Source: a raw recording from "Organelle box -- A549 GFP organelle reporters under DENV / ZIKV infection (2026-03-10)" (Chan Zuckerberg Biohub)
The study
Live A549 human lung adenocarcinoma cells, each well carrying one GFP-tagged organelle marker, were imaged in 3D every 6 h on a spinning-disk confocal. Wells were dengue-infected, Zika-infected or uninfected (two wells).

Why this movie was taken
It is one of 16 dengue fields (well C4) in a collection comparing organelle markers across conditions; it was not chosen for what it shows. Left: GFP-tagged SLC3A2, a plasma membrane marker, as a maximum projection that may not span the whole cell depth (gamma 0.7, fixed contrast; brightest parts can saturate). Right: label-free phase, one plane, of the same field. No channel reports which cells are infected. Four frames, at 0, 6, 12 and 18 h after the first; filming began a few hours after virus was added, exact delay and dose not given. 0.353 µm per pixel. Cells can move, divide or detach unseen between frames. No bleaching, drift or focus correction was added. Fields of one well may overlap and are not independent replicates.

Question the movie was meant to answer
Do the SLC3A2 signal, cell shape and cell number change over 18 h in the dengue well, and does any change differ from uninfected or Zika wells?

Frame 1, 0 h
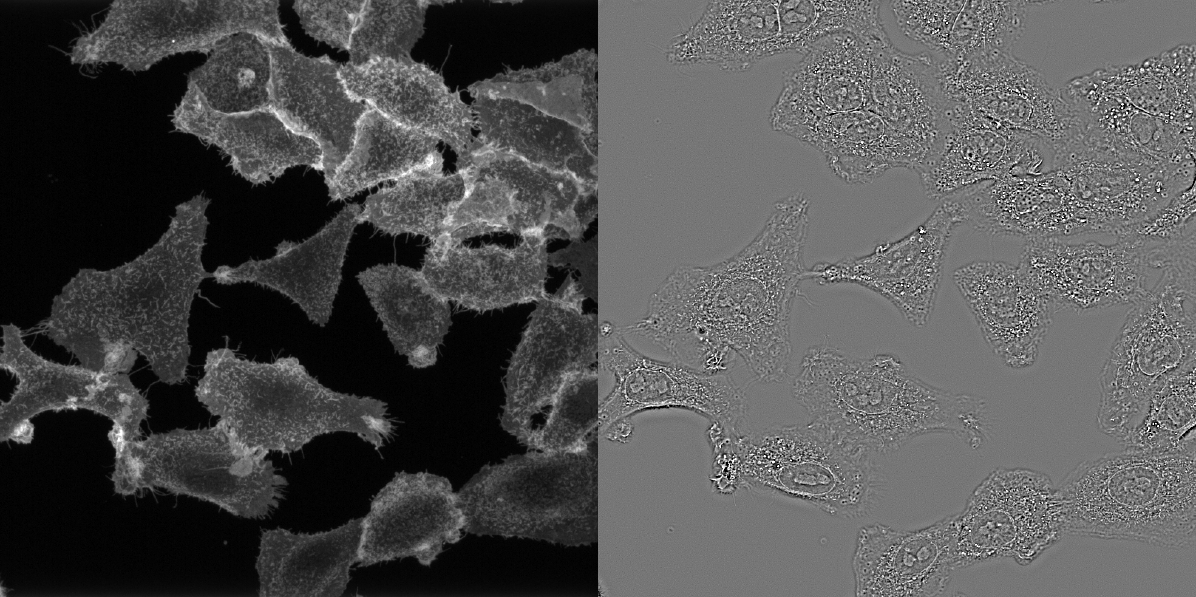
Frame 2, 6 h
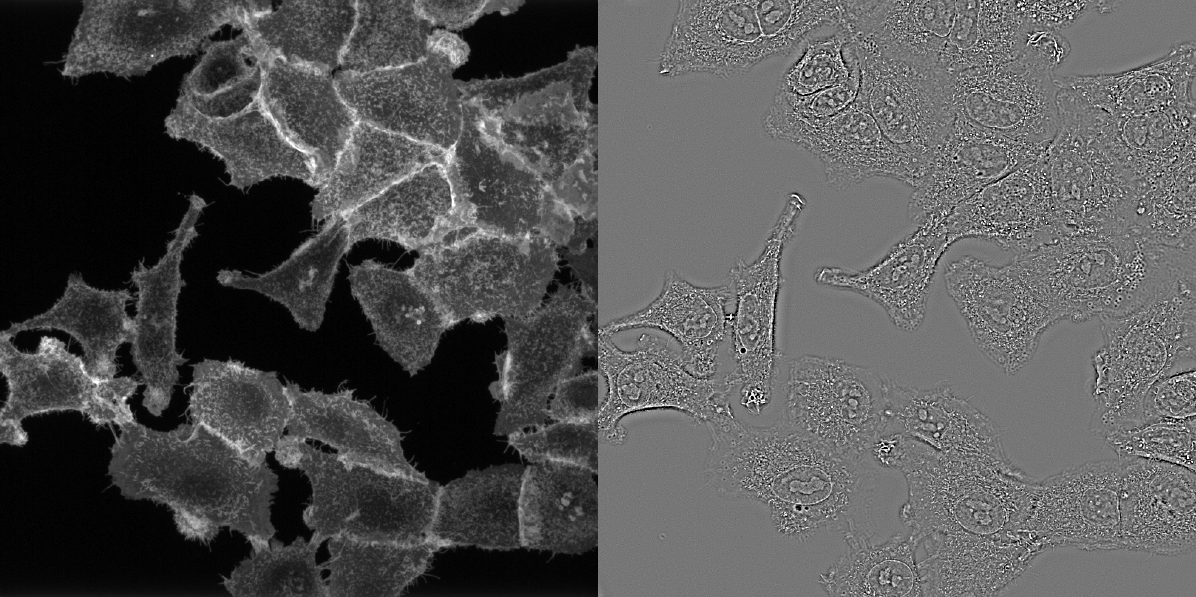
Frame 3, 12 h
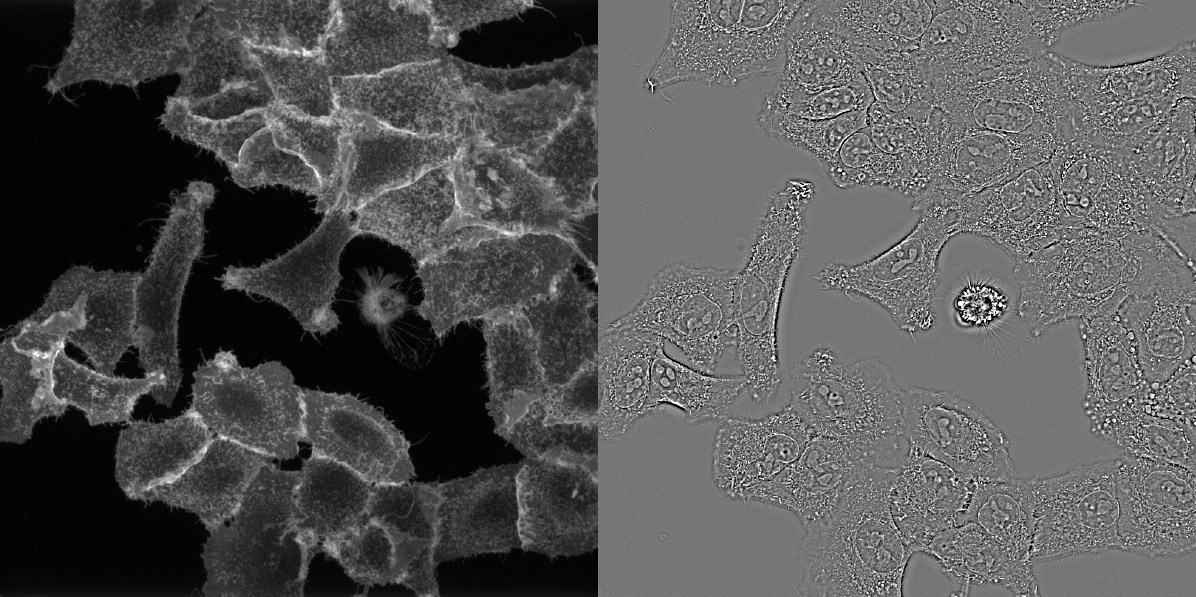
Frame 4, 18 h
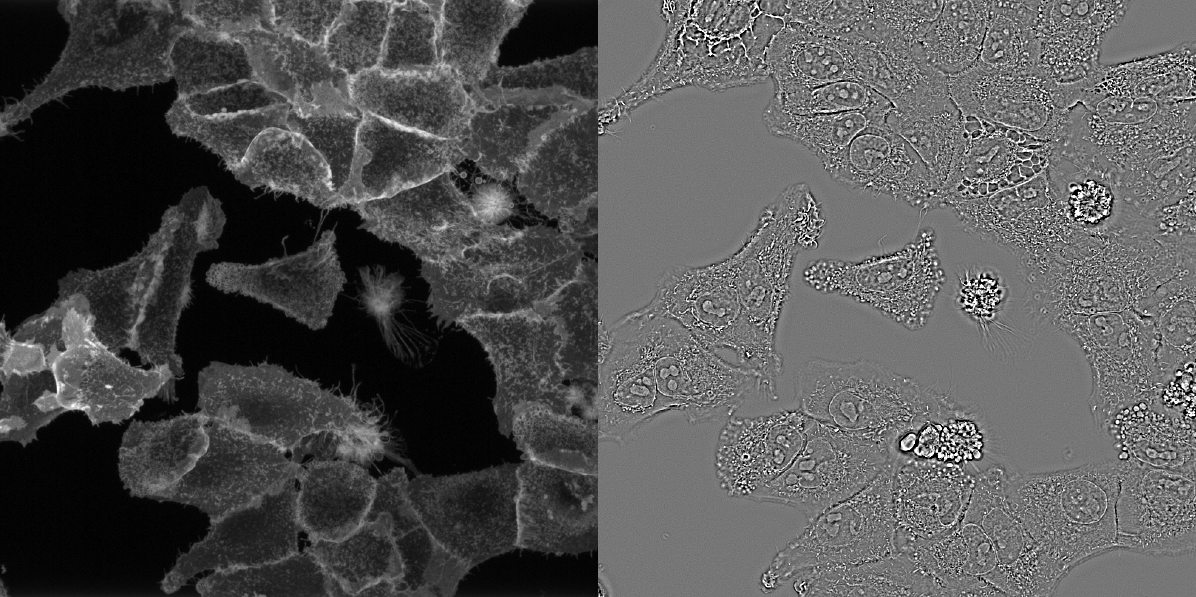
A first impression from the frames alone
Dying cell keeps the same asymmetric set of SLC3A2-coated retraction fibres for at least 6 h. Seen: at 12 and 18 h the rounded cell has a dense tuft on one side and a long fan on the other. The fan ends in a faint dotted arc that looks like the edge of the former footprint. The pattern is nearly the same in both frames while the body stays refractile. Known: retraction fibres are held at old adhesion sites, and SLC3A2 associates with β1 integrins. Inference: adhesion anchors and continuous plasma membrane outlast collapse of the cell body, and the asymmetry may record where the living cell gripped most strongly. Dying cells might leave SLC3A2-bearing membrane on the substrate that neighbours or virus could contact.

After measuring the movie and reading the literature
A dying cell stays moored to its footprint
One cell that had shrunk into a ball, probably dying, stayed tied for at least six hours to the outline of its former footprint by membrane threads whose outer ends barely moved, while the threads themselves shifted and bundled.

This report concerns one cell followed over one six-hour interval. Three things could not be tested: whether it was dying, whether adhesions held its fibres, and whether it was infected. No channel reports them.

A rounding cell does not let go everywhere at once: thin membrane threads, retraction fibres, still connect it to places where it was attached. This cell is spread at 0 and 6 h. By 12 h it is a granular, refractile ball with a short tuft on one side and a long fan on the other. The fan's dotted arc lies just inside the 6 h outline, so it plausibly marks the former footprint. At 18 h the tuft still matches (correlation 0.63, mirrored control 0.21), as do the fan's outer ends (0.52; 0.69 outermost; controls at most 0.28 and 0.45), within one or two pixels.

Some measurements go against the stronger claim. The middle of the fan matches no better than controls; its shafts swung and bundled while the body shifted and shrank. Some 4-12% of ordinary windows in these frames match as well, so the retention is real but not exceptional. Pattern and ends persisted; "the same set" of fibres is not shown.

Death is the likeliest reading. A mitotic cell in another field has a smooth body and even fibres, and is replaced by two spread cells by the next frame. This cell neither divided nor respread. Mitotic arrest remains possible.

Stronger grip on one side is not needed to explain the asymmetry. The old edge lay 25-28 µm away on the fan side and 14-17 µm on the tuft side, and fibre lengths roughly follow. Fibre density remains unexplained.

Generality is weak. By eye, about nine collapsed or blebbing bodies appear in six movies; four have fibres or beads, three of them in this movie and one in a Zika field. Only this fibre-bearing cell was caught in two frames. A collapsed body in an uninfected field persists without fibres, a case against a general rule, though it may be old debris; bodies lying on other cells cannot be judged.

The fibres also appear in the single-plane phase image, so the GFP projection did not create them. It could make shafts at different heights look bundled.

There is no source paper. The nearest known result is the apoptotic "footprint of death" (PMC12528690, opened), shown also in influenza-infected A549 cells and able to carry virus onward. What is left is duration: published footprints were followed rounding into vesicles over about one to four hours, whereas much of this one is still fibrous after at least six. It is a new example of a known behaviour.

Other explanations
1. Prolonged mitotic arrest, with or without later death: ~10%. For: rounding with retraction fibres is normal in mitosis. Against: granular phase, shrinkage, no division or respreading in 6 h. No DNA marker, so not excluded.
2. Fibres lost and re-formed, or a different cell at 18 h: ~5%. Against: tuft and tips match at 1-2 px above mirrored/rotated controls, arc retained. For: the middle of the fan does not match, so individual shafts may have been lost or replaced.
3. Asymmetry partly records uneven grip: ~20% as an added contribution (compatible with the main explanation). Geometry accounts for much of the fibre length; fibre density is unexplained and adhesion untested.
4. Dengue-specific effect: ~5%. No infection marker, one well; footprints form with many apoptotic stimuli; a weaker one appears in the Zika field. The fibre-free body in an uninfected field fits a difference but is one body, perhaps older debris.
5. Artefact: <1% for the existence of fibres (also in phase). The maximum projection could make shafts at different heights look bundled or crossing.

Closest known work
Nearest, opened: PMC12528690 (Nat Commun 2025, 'footprint of death'). Same: retracting apoptotic cells leave membrane-covered, substrate-bound material that does not exceed the original cell boundary, with thin fibres and integrins, talin and vinculin; seen in many cell types, including A549 infected with influenza A (time-lapse 19-24 h after infection); footprints can carry viral protein and virions and pass infection on. Differs: no dengue or Zika result appeared in the passages read, the SLC3A2 search gave no match, and there the membrane rounds into ~2 µm vesicles, quantified over about 1-4 h. Left as new: one SLC3A2-labelled example in a dengue-exposed well, still largely fibrous and joined to the body at least 6 h after collapse.
PMC7614879 (opened for selected passages): mitotic retraction fibres are tethered at their tips and keep a memory of interphase shape. Same geometry; mitosis, not death.
PMC5674152, PMC10397319 (not opened; search text): integrins at migrasome sites on retraction fibres.
PMC3125211, PMC3879186 (not opened; search text): CD98hc/SLC3A2 associates with integrin β1 / certain β subunits.

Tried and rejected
- Whole-fan rigid correlation: 0.06 high-pass at zero shift, best fits at the search limit. Shafts swing and the window includes a neighbour's moving edge.
- Angular profiles along arcs: weak (0.16-0.49), inconsistent shifts; shaft identity not claimed.
- Root-shear model: 0.41, no better than with an 8° pre-rotation (0.39-0.41); the fit can undo small rotations.
- Ordinary windows as a control: 12% reach 0.52, 4% reach 0.62. They include stable cell edges, so this bars calling retention exceptional but does not explain the fan-tip match.
- Automatic search for collapsed cells by phase texture: the low threshold gave 475 mostly ordinary regions; the higher one 47 regions, many still vacuolated, granular or edge regions, so cells were counted by eye from that sheet.
- Fluorescence loss over time: window includes neighbours, not used.
- Phase-panel correlation: no block above 0.3, no drift reference.

